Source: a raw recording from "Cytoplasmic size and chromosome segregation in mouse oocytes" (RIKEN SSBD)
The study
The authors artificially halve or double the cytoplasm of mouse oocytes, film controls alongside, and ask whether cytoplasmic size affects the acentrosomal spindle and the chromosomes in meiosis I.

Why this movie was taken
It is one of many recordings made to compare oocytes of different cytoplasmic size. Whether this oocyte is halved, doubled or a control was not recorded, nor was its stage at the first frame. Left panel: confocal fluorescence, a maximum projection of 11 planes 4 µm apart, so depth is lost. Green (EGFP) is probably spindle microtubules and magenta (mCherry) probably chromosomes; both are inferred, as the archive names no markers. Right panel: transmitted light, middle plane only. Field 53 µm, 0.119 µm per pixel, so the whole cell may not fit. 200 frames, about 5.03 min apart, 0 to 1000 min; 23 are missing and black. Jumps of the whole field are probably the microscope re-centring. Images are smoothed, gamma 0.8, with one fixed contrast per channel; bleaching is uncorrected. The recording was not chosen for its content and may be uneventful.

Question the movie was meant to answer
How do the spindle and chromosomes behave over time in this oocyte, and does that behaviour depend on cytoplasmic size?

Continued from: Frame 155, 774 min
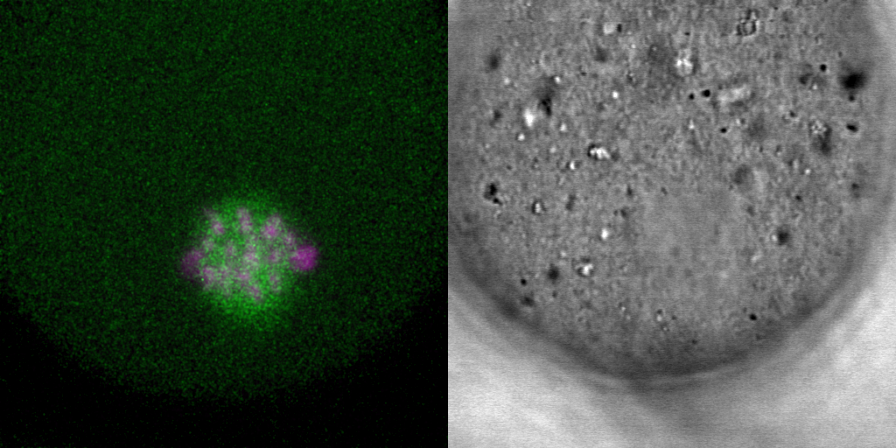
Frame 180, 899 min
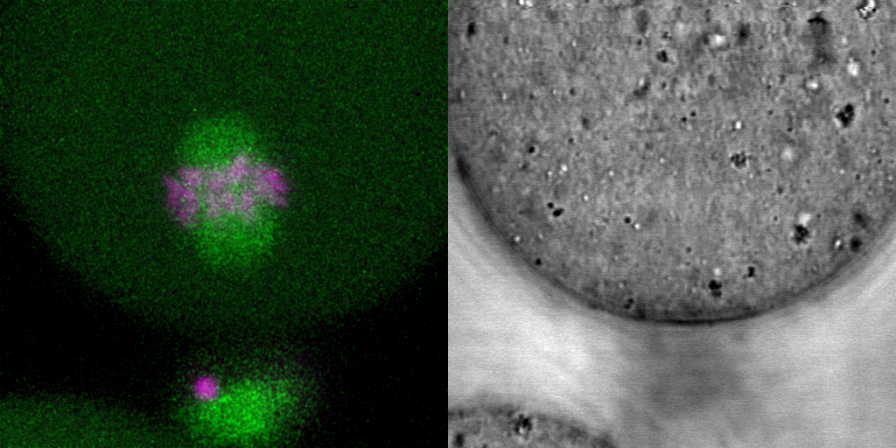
The oocyte still holds its meiosis II chromosomes at the equator without separating sisters, now more than five hours after a plate first formed, so metaphase II arrest is the best explanation. The chromosomes that looked scattered at 774 min form a band again by 784 min, only two frames later, supporting tilt over anaphase. At 834 min the spindle is about 20 µm long, with parallel rods along its axis, as expected if sisters are pulled from both poles. The plate loosens from about 844 min, is broadest near 884 to 889 min as the spindle foreshortens, and is tighter again at 899 min, probably from renewed tilting, though chromosome oscillation could add to it. Throughout, it spans about 15 µm, wider than the spindle, so some chromosomes persistently lie outside the main microtubule mass.

From about 884 min, and strongest at 899 min, a dense EGFP patch with a compact mCherry spot appears outside the cortex. It is probably the first polar body returning to view as imaging depth shifts, not a second extrusion, because the oocyte's plate is intact. A neighbour's polar body is also possible.

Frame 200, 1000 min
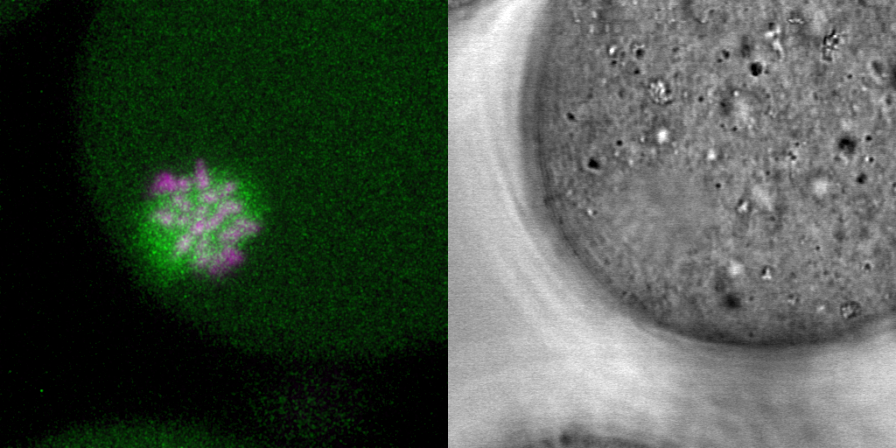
The oocyte ends the recording still holding its meiosis II chromosomes without separating sisters, about seven hours after a plate first formed. Metaphase II arrest remains the best explanation, although these markers do not show its molecular cause.

The plate is a band across the spindle at 915 min, begins to open from about 925 min, and is an oval of separate chromosomes by 985 to 1000 min. The spindle grows rounder too, but the chromosome groups at its sides persist, so it has probably tilted toward the viewer rather than lost alignment or entered anaphase. Its in-plane axis also turns by roughly 50°, mostly after 955 min. The gap between spindle and visible cortex narrows from about 8 µm to 2 or 3 µm; cell rolling could explain this, though in other oocytes actin-driven flow holds the MII spindle near the cortex.

The EGFP outside the cortex fades and returns, so its polar-body identity stays unresolved. Cortical curvature again suggests an oocyte about 60 µm across, compatible with halving, but this one recording cannot test size dependence.

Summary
A mouse oocyte builds its spindle without centrosomes, probably from acentriolar organizing centres and chromatin-driven nucleation, then discards half its genome in a small polar body. This oocyte began with an intact or just-failing germinal vesicle and lost it by 10 min. A microtubule ball formed, with chromosomes around its rim by 65 min; they drew into a belt by 111 min, and the spindle was clearly bipolar by 151 min. Chromosomes reached a metaphase-like plate only by about 270 to 290 min, after one late straggler returned from a pole. Anaphase I began around 412 to 417 min. Two sets were clear at 427 min and about 32 µm apart by 442 min, one in a polar body, while the division axis swung outward. The oocyte then rolled, carrying the polar body across its face. Its own set stayed compact at 497 min, individualised by 523 min without visible nuclear re-formation, and joined a new bipolar spindle by 558 min. A meiosis II plate formed by 578 min. No sister separation followed by 1000 min, so metaphase II arrest is likely, and the apparent scattering then is probably spindle tilt.

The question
The movie answers the first half of the question well: the spindle polarised before its chromosomes aligned, congression was slow, and division began roughly 6.8 h after envelope breakdown (291, 322, 417 and 427 min). No lagging chromosome was visible at 437 to 447 min, but projection prevents counting, so accurate segregation is not shown.

It does not answer whether cytoplasmic size matters. The size class is unrecorded, the cell overfills the field, and this recording has no comparison oocyte. A diameter of about 60 µm (764 and 1000 min), against 70 to 80 µm for mouse oocytes in other work (PMC4728387), hints at halving, but off-centre planes could explain it. Overall, the answer is partial.

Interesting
First, the probable polar body held an elongated microtubule array with scattered, condensed chromosomes at 578 min. It may have re-entered M phase with too few components, or without the forces, to align them. Another oocyte of this dataset shows similar polar bodies, so it is not peculiar to this cell. I am fairly sure, as the array overlies the blurred polar body, though depth is uncertain. Full-depth imaging with kinetochore and Cdk1-activity markers would test this.

Second, the meiosis II spindle polarised within about 25 min of its unpolarised ball, against roughly 45 to 85 min in meiosis I. In other mouse oocytes meiosis I relies on kinetochores for bipolarity, while upregulated factors such as Prc1 support kinetochore-independent routes in meiosis II (PMC7253481); this could explain the speed. The difference is fairly clear, though tilt may exaggerate it, and the cause is a guess. Labelling Prc1 and comparing many oocytes would help.

Third, the meiosis II plate repeatedly spanned about 15 µm, with chromosomes beyond the main microtubule mass. Edge kinetochores may be weakly attached, thin fibres may escape detection, or chromosomes may repel one another across the plate, as reported in other mouse MII spindles (PMC11423871). I am fairly sure of the position, but not the attachment. Cold-stable microtubule staining with kinetochore labels would distinguish these.

